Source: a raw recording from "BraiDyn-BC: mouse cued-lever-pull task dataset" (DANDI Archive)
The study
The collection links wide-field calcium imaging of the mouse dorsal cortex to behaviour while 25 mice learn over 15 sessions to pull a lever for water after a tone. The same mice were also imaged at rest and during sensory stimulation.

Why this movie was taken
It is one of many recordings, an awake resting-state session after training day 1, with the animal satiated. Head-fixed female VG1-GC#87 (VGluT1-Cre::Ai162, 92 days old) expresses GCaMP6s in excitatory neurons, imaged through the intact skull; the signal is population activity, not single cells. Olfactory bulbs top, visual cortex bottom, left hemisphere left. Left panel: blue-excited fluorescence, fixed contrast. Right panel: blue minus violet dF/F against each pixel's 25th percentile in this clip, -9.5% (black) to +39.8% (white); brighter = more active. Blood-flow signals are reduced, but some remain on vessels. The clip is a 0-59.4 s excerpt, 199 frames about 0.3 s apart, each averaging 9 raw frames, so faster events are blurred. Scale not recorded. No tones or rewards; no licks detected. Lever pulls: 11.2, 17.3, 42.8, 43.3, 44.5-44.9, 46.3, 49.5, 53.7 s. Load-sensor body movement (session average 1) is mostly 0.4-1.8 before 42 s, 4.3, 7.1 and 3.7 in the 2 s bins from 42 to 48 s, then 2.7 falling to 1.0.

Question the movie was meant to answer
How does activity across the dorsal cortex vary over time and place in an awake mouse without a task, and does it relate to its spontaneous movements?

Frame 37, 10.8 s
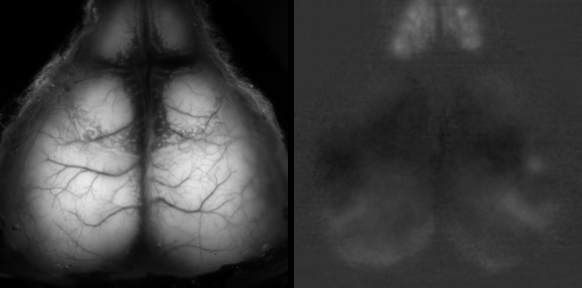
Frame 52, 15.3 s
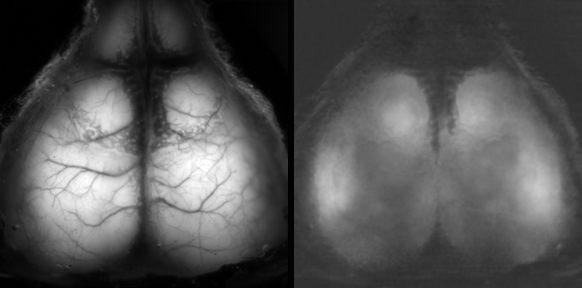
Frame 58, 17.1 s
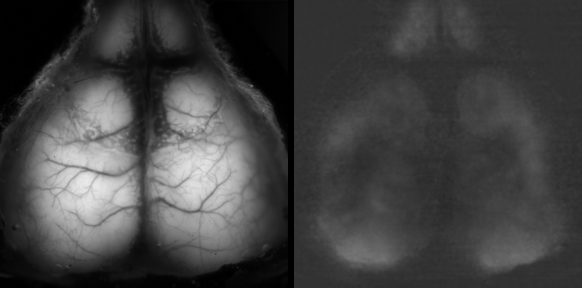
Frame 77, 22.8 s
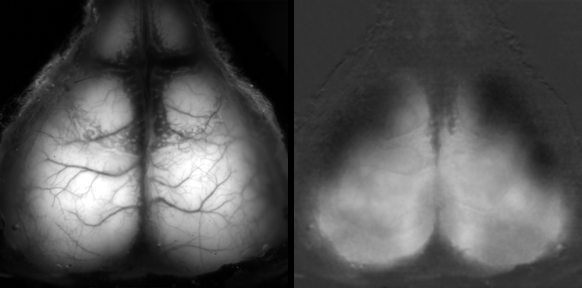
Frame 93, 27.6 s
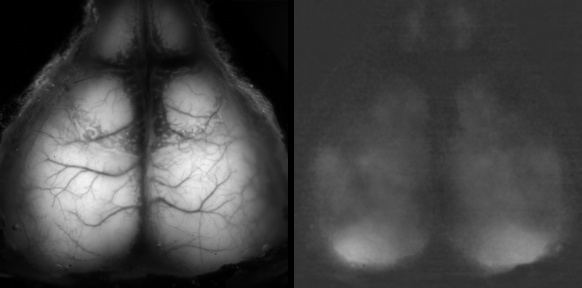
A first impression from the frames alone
Isolated or bout-starting pulls begin in a bulb-bright, frontal-low state. Seen: before the 11.2 s pull frontal cortex is near its lowest and the bulbs are bright (10.8 s). At 17.1 s frontal signal is falling with the bulbs on, just before the 17.3 s pull. At 42.3 s medial frontal cortex is dark and the bulbs bright, before the 42.8 s pull that opens the bout. The 46.3 s pull also comes out of this state. The 53.7 s pull is an exception (whisker network), 49.5 s is weak, and the same state near 4.8 and 28.8 s has no pull. Inference: sniffing or an arousal shift may open a window in which movement starts, with widespread frontal excitatory activity low rather than building. So few pulls could easily coincide by chance with a common state.

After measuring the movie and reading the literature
Bulb-bright, frontal-dim moments before some resting pulls
In one minute from one resting mouse, 5 of 6 separated lever pulls followed bright olfactory bulbs and a dim frontal cortex, but three belonged to one bout of movement, and in five other clips the same state preceded only 15 of 66 pulls, about what chance gives.

The decisive test, all resting pulls of the 25 mice at full frame rate, could not be run. The one that could, repetition in other clips, came out against the claim: the state preceded 15 of 66 pulls in five movies where chance gives 16.5.

In the main clip the observation is partly there. Averaged over the preceding second, bulbs were above and frontal cortex below their clip medians before 5 of 6 separated pulls, clearly at 11.2, 42.8, 46.3 and 49.5 s and weakly at 53.7 s. The 17.3 s pull, which the reader included, fails: frontal activity was still above its median and its trough came later. The dip covers lateral as well as medial frontal cortex and appears in raw blue fluorescence.

The proposed meaning, a window in which movement starts, is not supported. Six pulls give p 0.03; counting the 42-50 s movement bout once gives p 0.13. Dropping any of the bout's three pulls raises p above 0.05. The state fills 35% of the clip and 6 of its 10 sustained episodes have no pull. Another resting mouse spends 47 of 110 pull-free frames in it.

Some measurements favour the claim. This mouse's rest clip differs from its two task clips in joint state (p 0.02) and bulb (p<0.001), although counting the bout once leaves p 0.15 or 0.05 according to the gap. Frontal-low alone precedes pulls in pooled task clips (p 0.007) at the 1 s gap but not at 2 s. One resting control has a high, non-significant bulb rank before its few pulls.

Two ordinary relations may explain the picture. Bulb brightness follows body movement in 6 of 6 movies, consistent with the source paper's statement that bulb activity matches pupil dilation; in the main clip this rests mostly on the one bout. The bulb also trails frontal activity by about a second, significantly in 5 of 6 movies and marginally in this one. That bulb-bright, frontal-dim moments are tails of frontal events is only suggested: 5 of 6 movies agree in sign, 2 at p<=0.05. Sniffing and arousal were not measured.

Averaging to 0.3 s could shift a trough by one frame but not create a bulb rise lasting seconds; a one-minute excerpt with one bout could create the excess. The nearest opened paper, PMC9671502, reports motor cortex inhibition before self-initiated rewarded pulls. Only the bulb component and resting context would be new, with a probability of about 0.12.

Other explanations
A. A genuine context- or mouse-specific state preceding unrewarded resting pulls: about 15%. For: 5 of 6 pulls, p 0.03; rest-task contrast in this mouse p 0.02 joint, p<0.001 bulb; published pre-pull motor inhibition. Against: p 0.13 with the bout counted once; resting controls 6 of 21, expected 5.3; 47 of 110 frames in the state with no pull in another resting mouse. One mouse, one rest minute: context, satiety, training day and the movement bout cannot be separated.
B. Continuation of an ongoing bout (part of the best explanation). For: bulb already up from 41.1 s, load rising in the 40-42 s bin. Against: does not explain 11.2 s or the frontal lows. Not properly testable with 2 s load bins.
C. Blood-flow or correction residue making the frontal low: about 5%. For: 1:1 violet subtraction; midline signal correlates 0.73 with frontal, possibly cortical blur. Against: frontal goes -6.5, +2.9, -3.8% in consecutive 0.3 s frames, and raw blue shows similar ranks, although raw blue is itself not blood-flow corrected.
D. Averaging, baseline and excerpting: 0.3 s averages could move a trough relative to a pull by about one frame and so affect order, but not produce a bulb rise lasting seconds. The 25th-percentile baseline only offsets each pixel and ranks remove that. The 59.4 s excerpt with one bout could well produce the apparent excess.

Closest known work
Nearest opened: PMC9671502 (passages), head-fixed mice, widefield calcium, self-initiated rewarded lever pulls. Same: motor cortex lowered before pulls; pulls biased to phases of cortical activity. Differs: starts ~5 s before, rewarded with 3 s lockout, no bulb in the passages read; isolated unrewarded paw movements instead show a rise from ~2 s before. Left as new, if real: the bulb component and the unrewarded rest context. Neither is established here.
PMC12307678 (source, opened): bulb course follows pupil after task pulls; no resting alignment found.
PMC10120783 (opened, passages): before spontaneous locomotion, marginally lower or little-changed activation then a widespread ramp; no lever, no bulb in the passages read.
PMC9298976 (opened, passages): in rats, sniffing and motor-cortex gamma rise before locomotion after forebrain-bundle stimulation; motor cortex up, not down.
PMC13738511 (opened, only 2,031 characters available): phase of a resting rotational mode at a random cue predicts a pull in mice; cued, areas not stated in the text seen.
PMC13561358 (not opened; abstract): state-action coupling can be spurious when both are tied to movement onset.

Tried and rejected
Not runnable here, and needed: aligning all resting pulls of the 25 mice at 30 Hz with circular shifts; respiration, pupil and face video.
Run: gap 2 s in the main movie, joint 4 of 5, p 0.066; bulb 0.056, frontal 0.066, difference 0.015. One, two or three frames before: frontal low p<0.01, 0.03, 0.19; bulb high 0.02, 0.03, 0.05. Frontal boxes: all dip, so not specifically medial; raw blue: similar ranks. Pull-linked frontal rise in the main movie itself: not significant (+1.0, p 0.31 at gap >=1 s), unlike the controls. Leave-one-out, pooling, rest-task contrast and falling-tail test: a check. One script failed and was rerun.

